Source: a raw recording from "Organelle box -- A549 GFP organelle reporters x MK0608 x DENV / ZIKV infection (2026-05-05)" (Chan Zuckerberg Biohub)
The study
Live A549 human lung adenocarcinoma cells, each well carrying one GFP organelle marker and one mCherry virus reporter, are filmed with or without dengue or Zika virus, and with MK-0608 (an inhibitor of viral genome replication) or its solvent DMSO.

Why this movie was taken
It is one of many fields collected across marker, drug and virus combinations; nobody chose it for what it shows. This is an uninfected control with 30 µM MK-0608 (well B3); the matching control is uninfected with DMSO (well B2). Top left: GFP-SEC61B, marking endoplasmic reticulum (maximum projection, perhaps not the cells' whole depth). Top right: label-free phase, one plane. Bottom left: mCherry pAL40, a DENV infection sensor; from general knowledge, such sensors are anchored in the ER and move into the nucleus when cut by the viral protease. Bottom right: merge, GFP green, mCherry magenta. Spinning-disk confocal, 0.353 µm per pixel, four frames at 0, 6, 12 and 18 h after the first frame. Gamma 0.7, fixed contrast, bright parts can saturate; no bleaching, drift or focus correction. Cells can move, divide or detach unseen between frames.

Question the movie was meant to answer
Without virus but with the drug, what do the ER marker, the sensor and the cells look like over 18 h, and does anything change?

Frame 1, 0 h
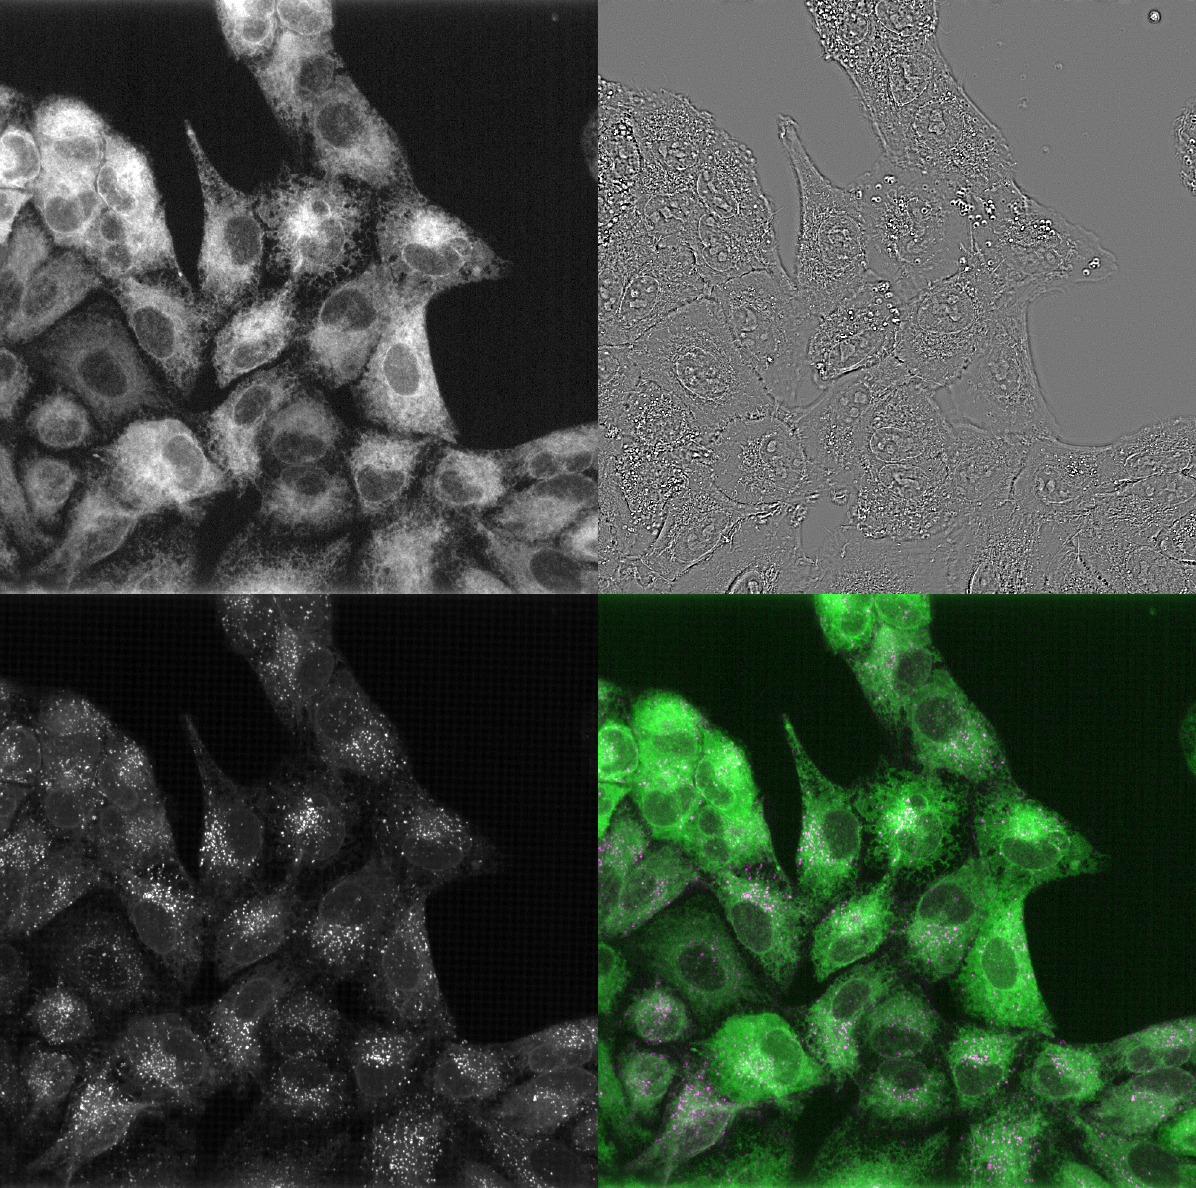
These A549 cells form a flat epithelial sheet with free edges, each carrying an ER marker and a dengue sensor. SEC61B belongs to the translocon, the channel through which new secretory and membrane proteins enter the ER. The GFP fusion accordingly outlines nuclear envelopes, fills the perinuclear cytoplasm and resolves into a lacy network in the thin cell margins. Its level differs several-fold between neighbours, probably through unequal expression and cell thickness.

In related sensors, the viral protease, which works at the ER membrane, cuts the ER anchor and frees mCherry to enter the nucleus. MK-0608, a nucleoside analogue, blocks viral RNA synthesis; with no virus here, this well tests whether drug and imaging alone disturb the cells or trip the sensor.

At the start the sensor looks uncleaved: no nucleus stands out as filled with mCherry. Besides a faint cytoplasmic haze, mCherry sits in bright puncta clustered beside many nuclei, which the ER marker does not mirror. These are probably lysosomes, where acid- and protease-resistant mCherry often outlasts its fusion partner, although sensor aggregates are possible. Phase shows spread cells with clear nucleoli and, in some, refractile vesicles or droplets of unknown identity. The cells look largely healthy, but drug effects cannot be judged without the DMSO control.

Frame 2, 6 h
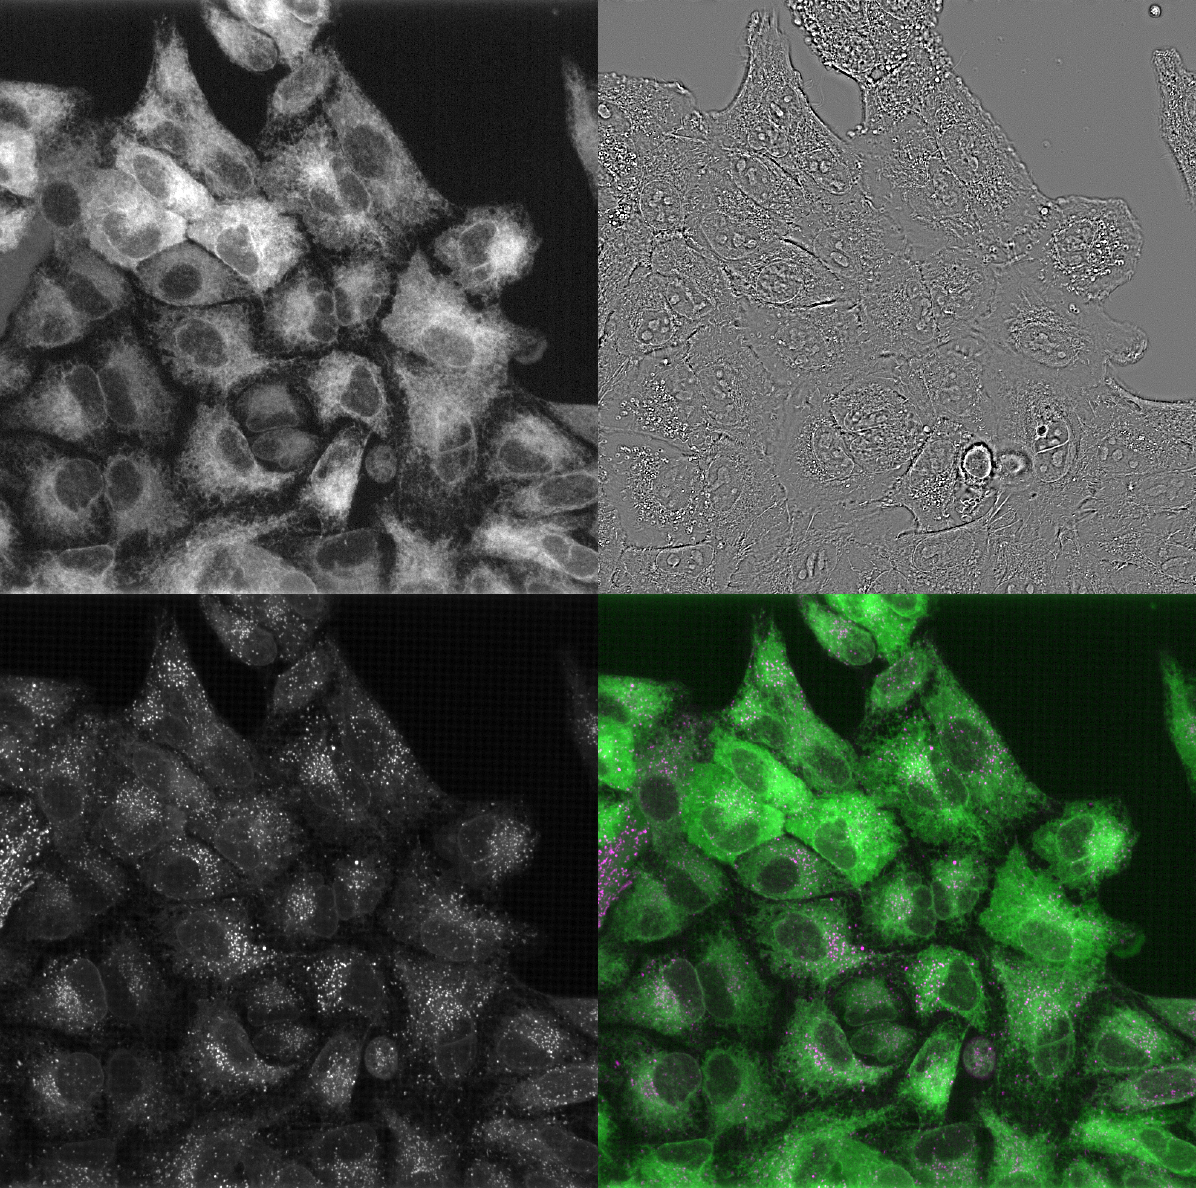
The A549 sheet is remodelling as its cells migrate and spread: cell-free ground falls from about 30% to 20% of the field, the deep notch in the upper edge at 0 h has largely filled, and edge cells extend into the free space. Neighbours have shuffled too much over six hours for most to be followed individually. Some closely paired cells with facing nuclei could be recent daughters, but one such pair differs clearly in sensor level, so facing nuclei alone do not prove it. No rounded mitotic cell is caught. One cell's nucleus, with thread-like texture and no distinct nucleoli, may be approaching mitosis.

SEC61B still marks intact nuclear envelopes and lacy peripheral ER, so neither drug nor imaging has caused obvious ER collapse. The sensor fills no nucleus. Its faint nuclear rims fit ER anchoring, and nuclei carry only a weak, even haze, no stronger on average than at 0 h. Its perinuclear puncta persist; the especially bright ones at the left edge belong to a cell whose GFP is unusually smooth, perhaps because that fusion is absent, poorly targeted or clipped. Similar smooth cells occur with DMSO, so the drug need not be the cause.

Within the sheet, a refractile round body about 10 µm across carries both markers, with a second rounded body out of focus beside it. The first is probably a dying cell or fragment, too small for a typical mitotic A549 cell, and such a lone event does not implicate the drug.

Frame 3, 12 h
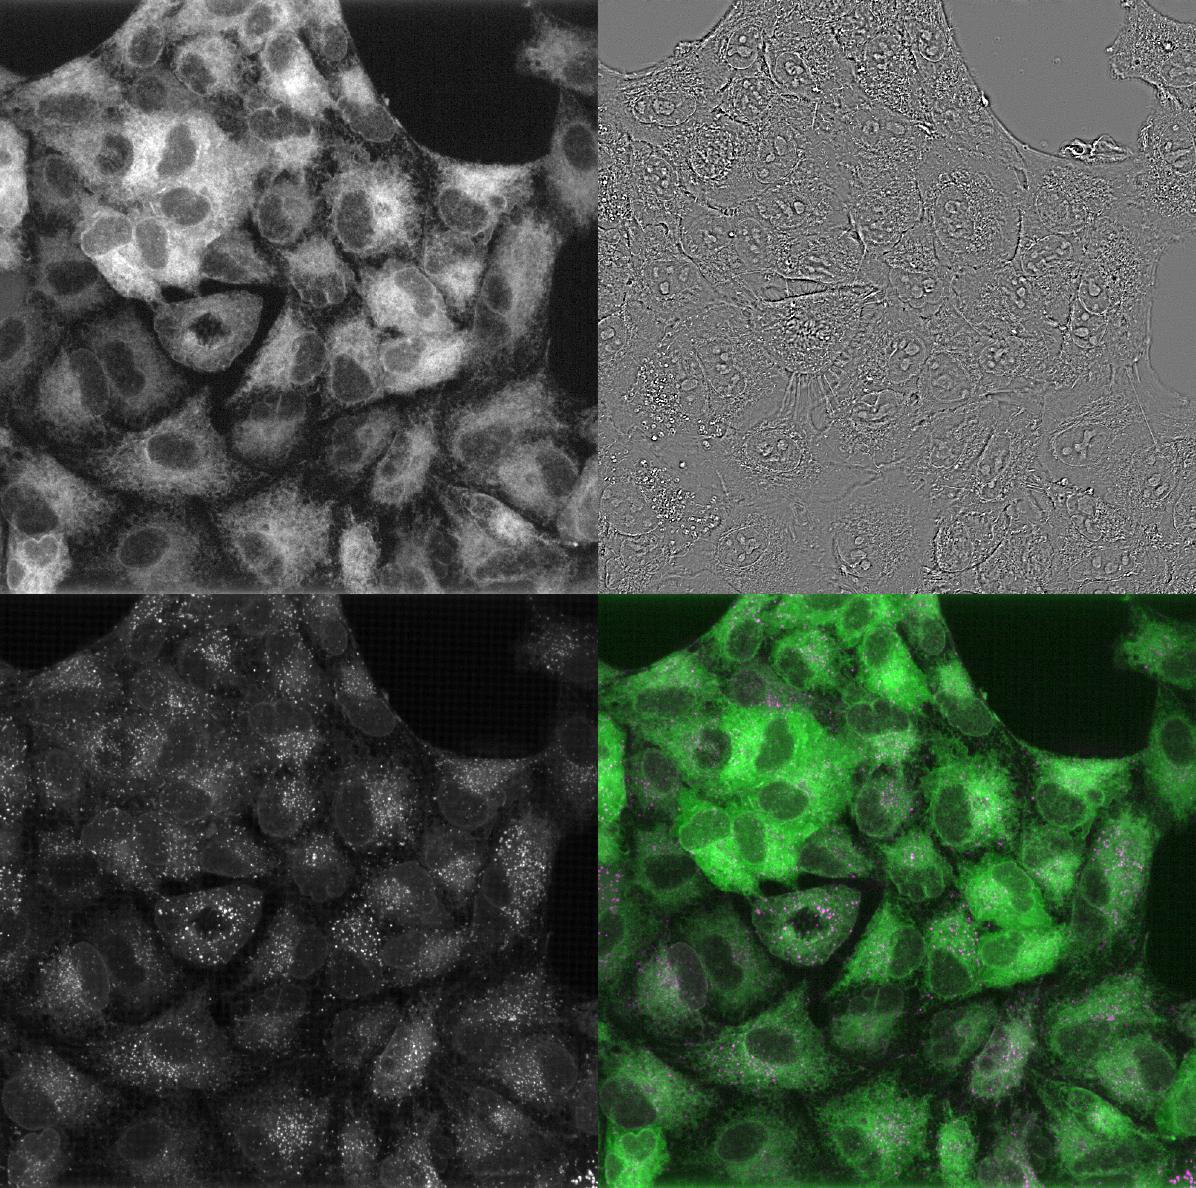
At least one A549 cell has entered mitosis under 30 µM MK-0608. Near the middle of the sheet, its body has pulled back from its neighbours but stays tethered by radiating retraction fibres. SEC61B no longer draws a smooth nuclear envelope there and instead surrounds an irregular, ER-poor centre, probably condensed chromosomes in prometaphase or metaphase. Its mCherry puncta are scattered rather than clustered beside a nucleus, fitting the reorganisation of microtubules that normally gather lysosomes there. One division does not show that the cycling rate is normal.

The sheet has also advanced and joined cells beyond its free edge, leaving about a tenth of the field open in three separate gaps. The largest has a smooth concave border spanning several cells, suggesting tension. Shorter smooth concave edges were already present at 0 and 6 h, so this is not a new state of the margin. In other epithelia, contractile actin cables predominate at such concave edges (PMC4510701); actin is not labelled here.

Interphase cells keep clear nuclear rims and reticular ER, and none has an mCherry-filled nucleus, so the sensor still appears uncleaved. The small round body is gone, whether detached, engulfed or moved away.

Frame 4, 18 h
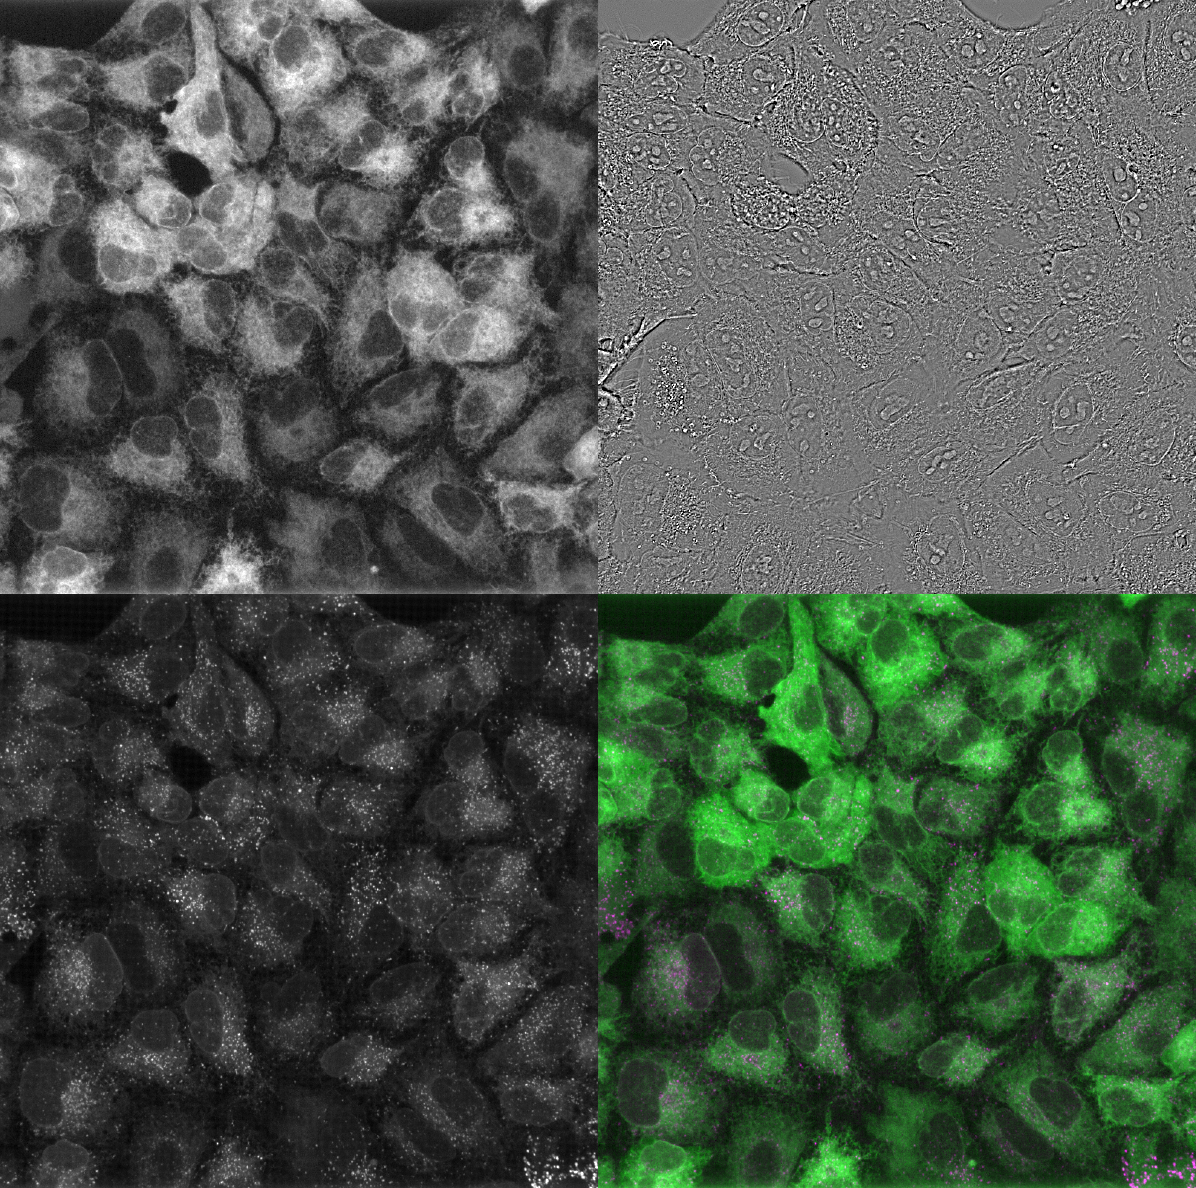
The A549 sheet has almost closed over its free space, with under 2% of the field still open: the concave gap open at 12 h is nearly filled, and the one at the right edge has closed, by migration and spreading with an unknown contribution from division. Closure is not uniform. A small hole of about 110 µm² now sits among the brightly SEC61B-labelled cells, probably where crawling neighbours pulled apart. At the left edge, a thick, refractile cell border has drawn back from its neighbour, leaving fibres across a second narrow opening.

The mitotic cell has gone, and interphase cells with smooth SEC61B nuclear rims occupy its area. It probably finished dividing and rebuilt its envelopes from ER membrane, but with six hours unseen its daughters cannot be identified. A few cells have lobed or multiple rimmed nuclei; some were already lobed at 12 h, and such nuclei also occur in DMSO fields.

Peripheral ER remains reticular, and mCherry remains in perinuclear puncta and faint nuclear rims, filling no nucleus. The puncta are about as numerous per cell area as at 0 h but have dimmed steadily while the diffuse sensor held level. Over 18 h, then, 30 µM MK-0608 and imaging caused no obvious sensor activation, ER collapse or widespread death.

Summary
A549 cells form a motile epithelial sheet in which the ER is continuous with the nuclear envelope. GFP-SEC61B, a translocon subunit, marks this membrane. The mCherry sensor presumably stays anchored there unless a viral protease cuts it.

At 0 h the sheet had wide free edges, reticular peripheral ER, smooth nuclear rims and mCherry puncta beside many nuclei. By 6 h cells had migrated into the open space, and one small round body carrying both markers was probably a dying cell or fragment. At 12 h one cell was in mitosis. It was tethered by retraction fibres, had no SEC61B nuclear rim, and its ER surrounded a region probably holding condensed chromosomes. Three gaps remained, the largest with a smooth concave border. By 18 h the sheet had nearly closed and interphase cells occupied the mitotic cell's area, although its daughters could not be identified. A small new hole had opened among bright SEC61B cells, and a cell border at the left edge had retracted. Throughout, no interphase nucleus filled with mCherry.

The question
The movie answers this well for the sensor and only partly for the drug. All four frames show reticular ER with nuclear rims in interphase cells, and sensor in faint rims and perinuclear puncta. Nuclei carry only a weak haze, on average dimmer than or level with nearby diffuse cytoplasm and no stronger at 18 h than at 0 h. The sensor therefore shows no obvious activation without virus under 30 µM MK-0608. What changes is the sheet: open ground falls from about 30% to 20, 10 and under 2% of the field, and a cell enters mitosis at 12 h. Widespread death is not seen, though detached cells could be missed. The puncta also dim: bright ones fall from about 28 to 10 per 1000 µm² of cell area, while all detected puncta fall only from 70 to 65 and the diffuse sensor stays level.

Three fields of the DMSO well also show gap closure and dimming puncta, and mitoses and lobed nuclei occur there too, so none of these needs the drug. With one well per condition and differing cell density, smaller effects on growth or migration remain untested. Sensor responsiveness needs an infected well.

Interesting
1. Sensor mCherry collects in puncta, exceptionally bright in cells at the left edge at 6 h and in the lower right corner at 12 and 18 h. They probably reflect lysosomal turnover (moderate confidence), since mCherry keeps its fluorescence in lysosomes (PMC3931630), although aggregates are possible. Their fading beside a level diffuse pool could mean that old, stored mCherry bleaches or is lost without being replaced (low confidence). They could confound automated scoring of infection. LAMP1 co-staining, bafilomycin, unexposed fields and blots for mCherry fragments would test this.

2. The largest gap at 12 h has a smooth concave border spanning several cells; shorter concave edges were present from 0 h. Cells may share tension through an actin cable (low to moderate confidence), which in other epithelia predominates at concave edges (PMC4510701), or simply be stretched between anchored corners. Live actin imaging, laser cuts and myosin inhibition would distinguish these.

3. Some cells have lobed or multiple rimmed nuclei, including a cluster in the upper left at 0 h. They may reflect past division errors, or overlap in the projection (moderate confidence that some are real). Their presence from the first frame, and in DMSO fields, gives no evidence that the drug or filming caused them. A DNA dye, frequent imaging and counts against DMSO would help.

